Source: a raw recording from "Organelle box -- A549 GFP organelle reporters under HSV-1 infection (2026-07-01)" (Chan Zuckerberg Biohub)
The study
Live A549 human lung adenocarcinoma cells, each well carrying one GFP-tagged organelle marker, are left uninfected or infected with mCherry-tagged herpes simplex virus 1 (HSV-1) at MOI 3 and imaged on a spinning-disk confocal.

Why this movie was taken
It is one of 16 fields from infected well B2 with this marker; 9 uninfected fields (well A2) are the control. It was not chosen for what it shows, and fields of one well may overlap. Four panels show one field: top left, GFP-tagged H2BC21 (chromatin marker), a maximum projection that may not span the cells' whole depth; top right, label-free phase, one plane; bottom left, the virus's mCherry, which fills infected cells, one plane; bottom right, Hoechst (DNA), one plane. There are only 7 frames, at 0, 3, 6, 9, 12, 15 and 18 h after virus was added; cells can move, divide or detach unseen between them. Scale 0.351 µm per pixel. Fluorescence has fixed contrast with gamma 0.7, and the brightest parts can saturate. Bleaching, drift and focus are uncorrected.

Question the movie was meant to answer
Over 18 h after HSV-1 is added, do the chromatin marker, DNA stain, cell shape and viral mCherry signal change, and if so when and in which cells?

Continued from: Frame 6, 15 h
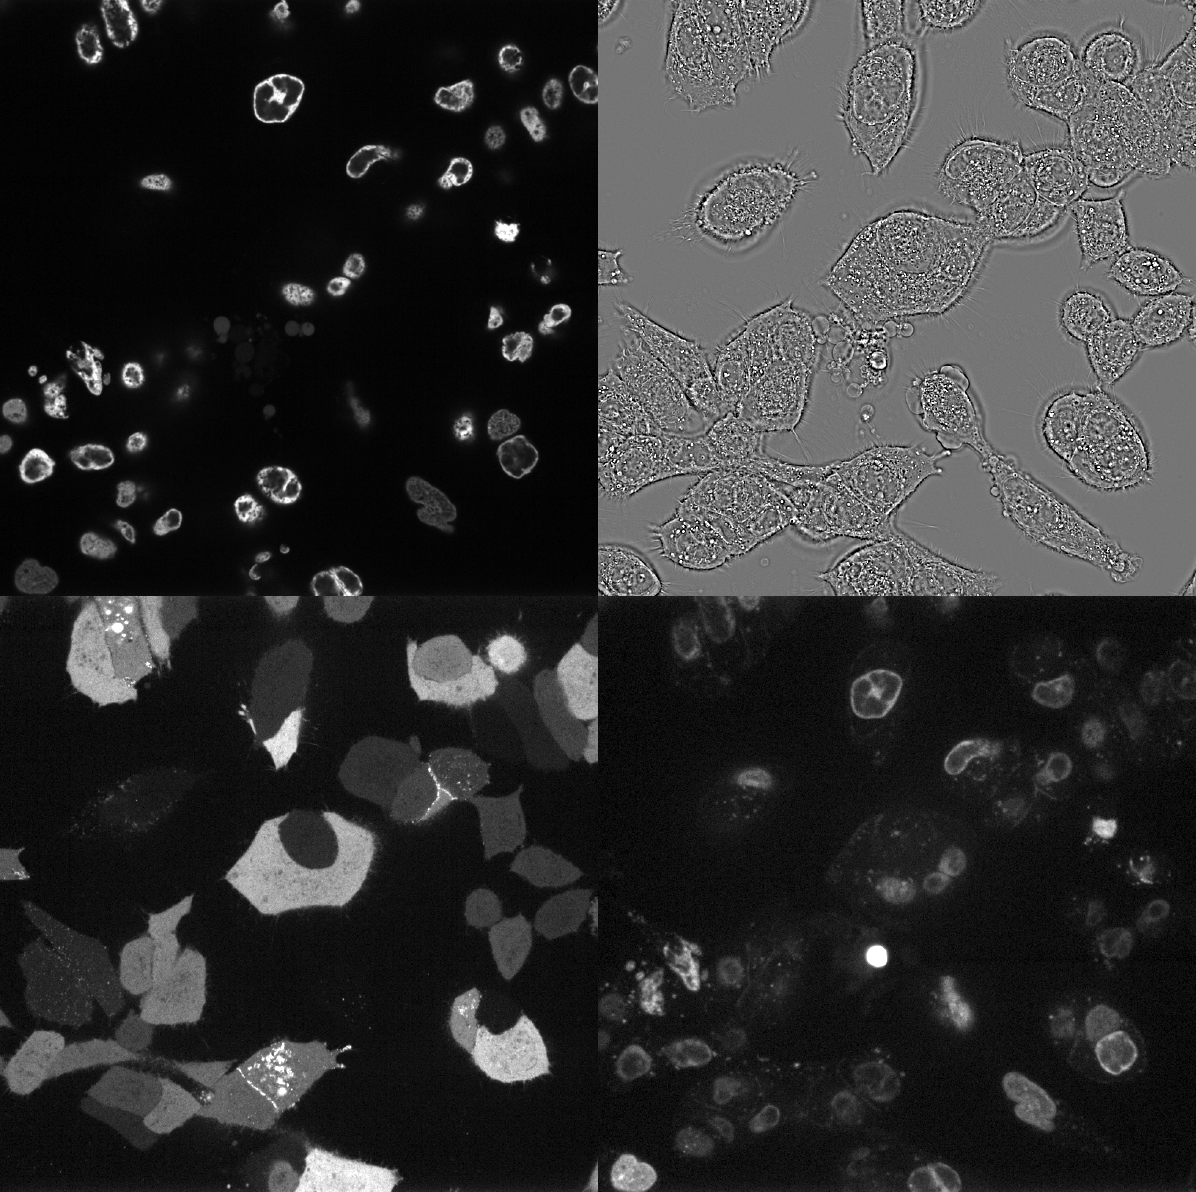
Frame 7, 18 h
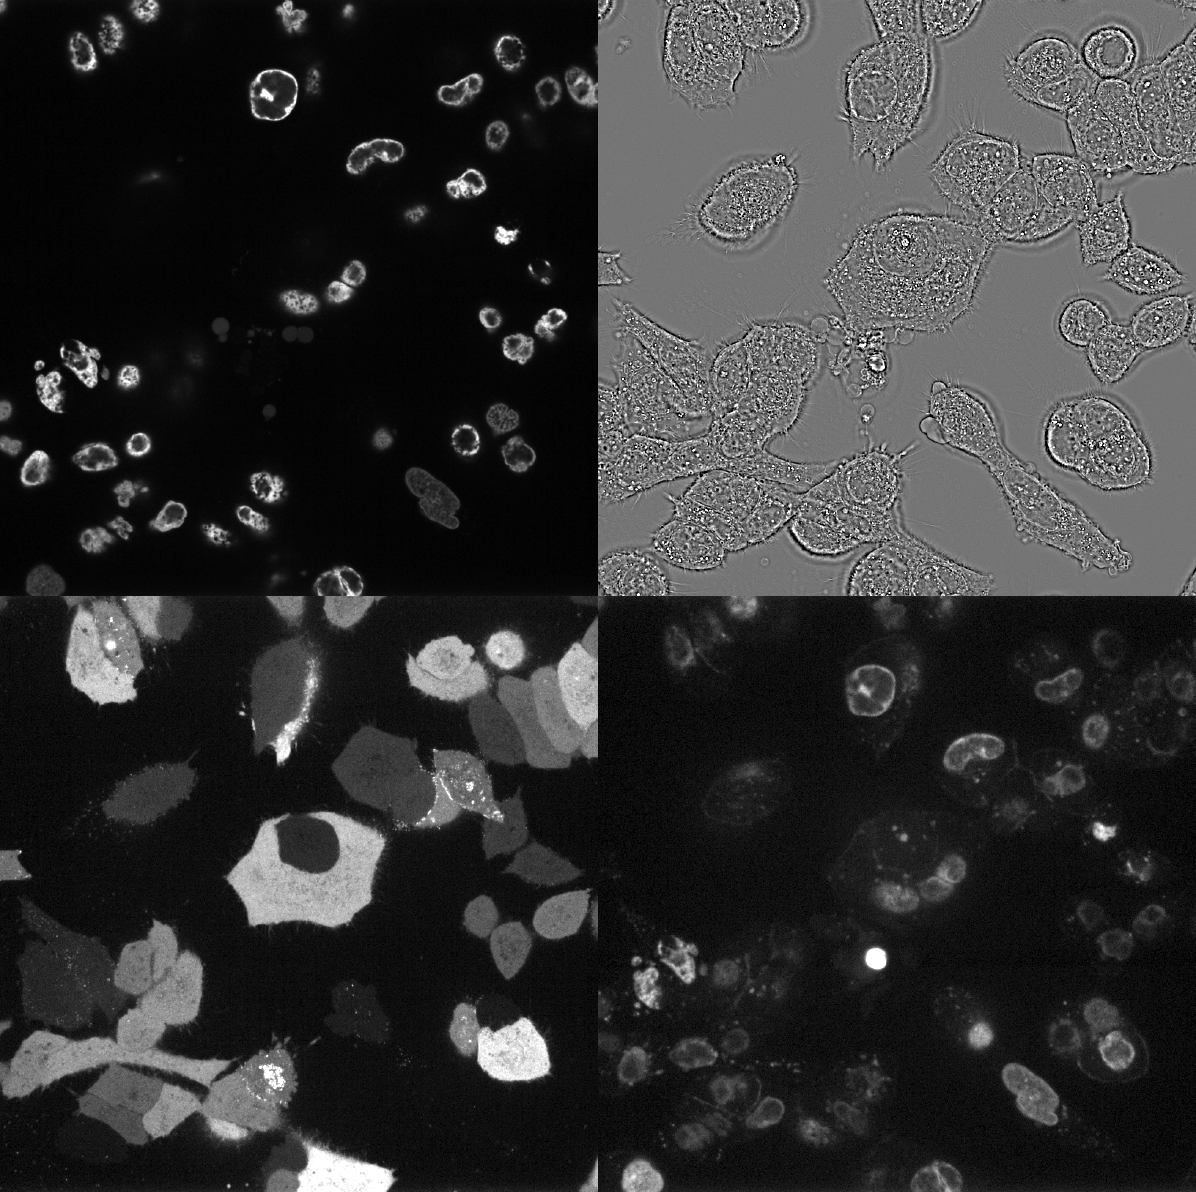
The spread of viral expression is nearing completion, and some late cells are repeating the earlier chromatin changes. The lagging cells at upper right brighten in mCherry while a small, textured nucleus among them becomes a thin H2BC21 rim. This fits staggered replication compartments, though viral DNA remains unlabelled. At lower right, the nucleus beside the brightest cell shows as a ring rather than the compact clump of 15 h, but it was already hollow at 9 h, so this is probably shrinkage or tilt rather than a new event. The small nucleus next to it stays unhollowed, with coarse chromatin and very faint mCherry. The isolated cell at left, only speckled at 15 h, now fills evenly and faintly with mCherry, suggesting its own expression, while its H2BC21 and Hoechst blur and fade, more like a nucleus leaving the imaged depth than chromatin loss.

The shrunken, blebbing cell is still alive enough to gain faint mCherry, and has fewer blebs, but its nucleus has rounded into a small compact mass, so it may yet be dying. The neighbouring spindle cell remains mCherry-negative with evenly textured chromatin. The two daughter cells at left keep broken chromatin and mCherry that has barely risen since 12 h.

Junctional mCherry fragments, and puncta in the mottled cell gather into one cluster, so junction targeting looks transient. Near the top, a bright cell becomes a speckled strip along its neighbour. Most infected cells remain attached. Uninfected wells at this age are flat, dividing and without rims, voids or mCherry, so general culture stress does not explain these changes.

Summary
HSV-1 takes over the nucleus, switching on viral genes and building replication compartments that displace host chromatin. At 0 h these A549 cells form a patchy sheet with no clear viral mCherry and mostly textured, oval nuclei. By 3 h many nuclei show smaller, rounder gaps in chromatin, possibly an early response. By 6 h the sheet has retracted, mostly in cells without detectable mCherry, and a few cells express it faintly. By 9 h well over a dozen do, and in most of these H2BC21 and Hoechst form rims around large voids. This fits expanding replication compartments, although viral DNA is unlabelled. From 12 to 18 h lagging cells brighten and several repeat the rim-and-void change, so infection advances on a different clock in each cell. One cell collapsed by 9 h without strong mCherry, another vanished by 15 h, and one faintly positive cell apparently divided into two with broken nuclei, yet most infected cells stay attached. A few cells remain mCherry-negative with textured nuclei to the end.

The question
All four readouts change, and three uninfected fields checked show no viral mCherry, no retraction and no rims or voids; their cells keep dividing. Chromatin gaps may change by 3 h; cell shape changes clearly by 6 h, across cells with and without mCherry. Viral mCherry is faint in a few cells at 6 h, widespread at 9 h and stronger through 18 h. H2BC21 rims and voids are clear from 9 h, mainly in mCherry-positive cells; Hoechst shows the same pattern less sharply. Typical nuclear outlines shrink from about 200 to 110 µm² and mean H2BC21 signal falls about 40%, against little change in outline and a roughly 5–15% fall in signal without virus. Hoechst halves by 6 h, sooner than in uninfected cells, but those dim almost as far by 18 h, so bleaching or dye loss explains much of it. The link to mCherry is imperfect: one hollowed nucleus near the top preceded strong mCherry, and some bright cells have clumped chromatin. Three-hour gaps and limited imaging depth obscure order and identity.

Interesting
1. Several holdouts, including the lower-right spindle cell and the lower-left cell, have dim H2BC21 but relatively strong Hoechst. The small nucleus beside two positive cells resembled them but gained faint mCherry and coarser chromatin by 15–18 h. Polyploidy, cell-cycle state, dye load or a different subclone could reduce permissiveness; in fibroblasts, cells later in the cycle express fewer viral genes [PMC6570482]. Confidence is low, because a dim neighbour was hollowed. The divided cell's weak mCherry also fits a cell-cycle effect. Test by correlating starting intensities with mCherry onset across fields, with and without Hoechst.

2. The bright central cell nearly encloses a round body with little mCherry by 18 h. A nucleus lay there at 9 h, but none is evident from 12 h. A second such body at upper right also lacks a visible nucleus yet fills brightly with mCherry, so at least that one is probably a living infected cell. A nucleus lifted above the imaged depth, engulfment, a vacuole or simple overlap could explain them. Confidence is low. Test with full-depth z-stacks, membrane dye and lysosomal markers.

3. mCherry beads appear at a cell contact by 9 h, line contacts at 12–15 h, then fragment by 18 h, possibly viral or vesicular cargo directed to junctions, as in HSV-1 cell-to-cell spread [PMC8704881]. The pattern is clear, its identity uncertain. Test with capsid, glycoprotein and junction labels at minute intervals.

